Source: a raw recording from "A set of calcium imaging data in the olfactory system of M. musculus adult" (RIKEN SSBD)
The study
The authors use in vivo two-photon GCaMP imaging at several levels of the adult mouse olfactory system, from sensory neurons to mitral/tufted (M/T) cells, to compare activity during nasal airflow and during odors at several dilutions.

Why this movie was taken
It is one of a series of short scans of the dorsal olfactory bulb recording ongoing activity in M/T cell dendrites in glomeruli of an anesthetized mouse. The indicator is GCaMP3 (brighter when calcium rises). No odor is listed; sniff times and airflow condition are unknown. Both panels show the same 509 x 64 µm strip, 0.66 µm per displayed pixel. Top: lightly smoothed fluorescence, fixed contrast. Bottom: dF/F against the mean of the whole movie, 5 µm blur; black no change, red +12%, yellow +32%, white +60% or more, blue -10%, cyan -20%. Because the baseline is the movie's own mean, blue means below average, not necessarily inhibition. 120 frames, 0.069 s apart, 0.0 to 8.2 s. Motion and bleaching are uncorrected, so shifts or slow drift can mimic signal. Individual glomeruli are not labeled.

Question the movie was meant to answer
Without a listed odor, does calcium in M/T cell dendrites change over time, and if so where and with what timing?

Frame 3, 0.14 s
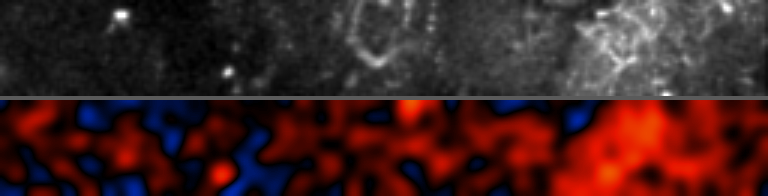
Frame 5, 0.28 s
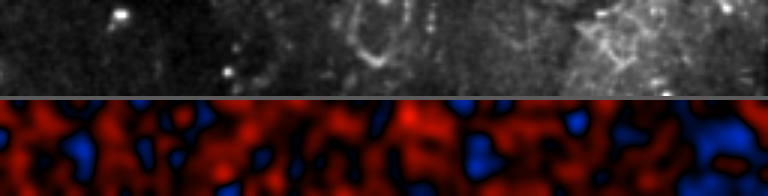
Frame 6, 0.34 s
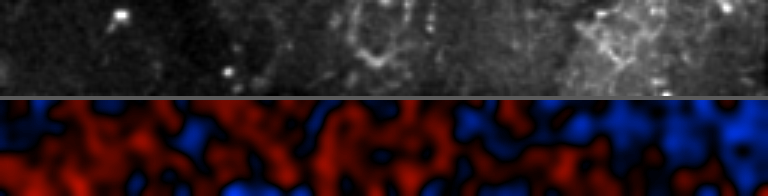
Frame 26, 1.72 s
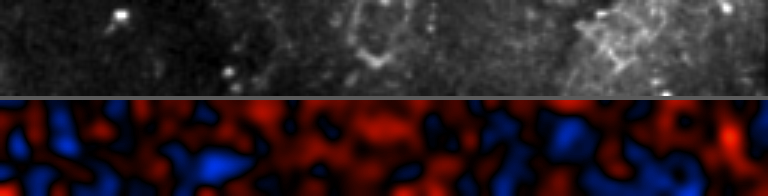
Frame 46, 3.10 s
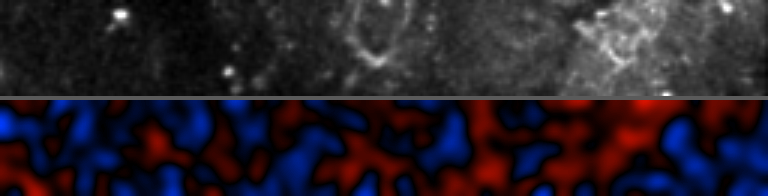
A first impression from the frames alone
Two adjoining territories share one ~2.8 Hz rhythm, but the neuropil runs about a quarter cycle behind the tuft. Seen: at 7.24 s the tuft is raised and the neuropil near or below its mean. At 7.37-7.44 s the neuropil is raised while the tuft has gone low. The same order appears around 5.51-5.58 s, and at 4.41 s the neuropil is low as the tuft peaks. The earlier notes measured a lag of about 0.08 s in both halves of the movie. Established: airflow-sensitive sensory neurons and M/T cells can lock to different breathing phases. Inference: neighbouring glomeruli receive input at different moments of each breath, or the later one is delayed by local inhibition. A rigid movement should give changes in phase or in opposition, not a quarter cycle; uneven tissue movement could still imitate it.

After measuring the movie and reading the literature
Neighboring olfactory patches pulse together, out of step
With no odor listed, two touching patches of the mouse's smell center brighten at the same breathing-like rate of about three times a second, but the dimmer patch peaks about a tenth of a second after its neighbor, with a sharp switch at the border between them.

What could not be tested comes first. No breathing trace, calcium-insensitive marker or naris block comes with these movies, so neither the pacemaker nor the cause of the lag is shown.

The first reader saw two touching areas of the olfactory bulb, a finely branched tuft and a dimmer patch, share a rhythm while the dimmer patch ran about a quarter cycle late. The pixels confirm this. Both peak at 2.81-2.82 Hz. The dimmer patch lags by 93 degrees, about 0.09 s, with a 95% range of 74-121 degrees, in 8 of 8 separate blocks (p = 0.0008). A more conservative surrogate was only borderline (p = 0.079). Phase is nearly flat in each area and jumps across about 16 um.

Could the recording or display have made it? The row-by-row scan delay is visible, but the lag within the same rows is still 79-93 degrees. Blurring or spilled light would soften the border and shrink the lag, not create it. Small rhythmic sideways shifts may exist, up to 0.04 pixel, but would give under about 0.1% modulation in the areas tested, against 1.7-8.4% seen. A fast source folded down by the frame rate would need a different frequency in the main movie than in the others. The reader's claim that movement could not give a quarter cycle is unsound, since an artefact in one area and calcium in the other could differ by any phase. Movement in depth remains open: most bright structures show no rhythm, but one ring has a weak one near the lagging phase.

Two of the three other movies show the same kind of pattern. In file 31, three adjoining areas sit at -73, 0 and +53 degrees. In file 71, two areas about 250 um apart are in step while the area between lags by 72 degrees. With the main movie, 3 of 3 chosen touching pairs differ. Against a general rule, the area right of the main tuft is in phase with it, and I set the areas in the other movies after seeing their maps. Motion regression shifts phases by up to 28 degrees but keeps their order.

The best explanation is that different glomeruli can lock to different phases of nasal airflow. The rate fits anesthetized breathing; that link is inferred. Late sensory input, delayed inhibition and a different mix of mitral and tufted cells all remain possible.

This is a known kind of result. The nearest paper I opened, PMC7378796, reports odor-free sniff locking with varied phase. The probable source paper, which I could not read, has phase coding in its title. Only the local phase step is left as possibly new, and it may be just what this movie was taken to show.

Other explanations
1. Sideways motion (about 2%). Rhythmic x shifts may be present: 0.02 px in the main movie (SNR 2.3), 0.035 px in file 71 (SNR 3.4), 0.04 px in file 31 (SNR 4.4). A full 1 px shift of the static image would modulate the lagging or leading areas by 0.3% (main), 2.2% (71), 1.3% and 1.8% (31), so the measured shifts give under about 0.1%, against 1.7-8.4% seen. A synthetic 0.1 px shift was recovered. The reader's argument that motion cannot give a quarter cycle is wrong: an artefact in the neuropil plus real calcium in the tuft could differ by any phase. Size excludes this rival.
2. Movement in depth or a weak strip-wide optical signal (about 10% for the main neuropil). Two puncta and a dot row show nothing (SNR 0.5-0.6), but the V-shaped ring has a weak 1% signal at -107 deg, SNR 2.1, and the middle strip averages -90 to -96 deg, not consistent across blocks (p = 0.28). Subtracting the left-field trace leaves -89 deg, SNR 4.0. A smooth tilt does not fit the step or the 0/-72/0 pattern in file 71. Not closed without a red marker.
3. Line-scan delay: excluded in main; same-row phase also kept in 71 and 31.
4. Light spilling from the tuft: would shrink the lag. It is equal far from and near the border (-95, -91, -94 deg).
5. Slower calcium clearance alone (about 8%): one-pole filters differ by under 90 deg, realistically 20-40 deg (inference); file 31 spans about 126 deg. May contribute.
6. Mitral versus tufted mix, or delayed inhibition: not excluded, variants of the main explanation. PMC7378796 reports different sniff latencies in the two cell types.

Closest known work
Nearest opened: PMC7378796, odor-free sniff-locking by two-photon GCaMP6f in anesthetized and awake mice, with preferred-phase distributions for sensory-terminal glomeruli and separately for tufted and mitral cells. Same: rhythm, no odor, anesthesia, varied phase. Differs: breathing was measured, and the passages I read show no phase step between touching glomeruli in mitral/tufted dendrites. What is left as new is only that local step.
Iwata et al. 2017 (not found in PMC, not opened): probable source, phase coding by airflow sensing; seen only through citations.
PMC6597857 (opened): inhalation-linked dynamics by cell type, mostly with odor; clean-air responses in under 10% of cells.
PMC8059884 (opened): glutamate input to mitral/tufted dendrites; says sensory inputs have glomerulus- and odorant-specific latencies. Odor-evoked.
PMC8578712 (opened): sensory-neuron latencies span about 250 ms in a glomerulus- and odorant-specific way. Odor-evoked.
PMC3610170 (search abstract only, not opened): sniff timing predicts odor-evoked mitral/tufted imaging.

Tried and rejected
First motion script failed on a library argument; replaced by gradient-based registration with a synthetic-shift control, then extended to all four movies.
Phase-randomized narrow-band surrogate: p = 0.079 for the neuropil. It keeps the neuropil's own spectral peak and has few independent cycles; the block test gives p = 0.0008. Both are reported.
Neuropil modulation versus image gradient: correlations 0.11, -0.04 and -0.02.
Too weak or mixed to use: file 75 second area; file 71 x 196-222 (SNR 1.5) and x 45-65, which straddles a border (row bands 9, -62, -77, -69 deg); file 31 x 50-85, near antiphase (SNR 2.1), and x 5-35 (SNR 1.5).

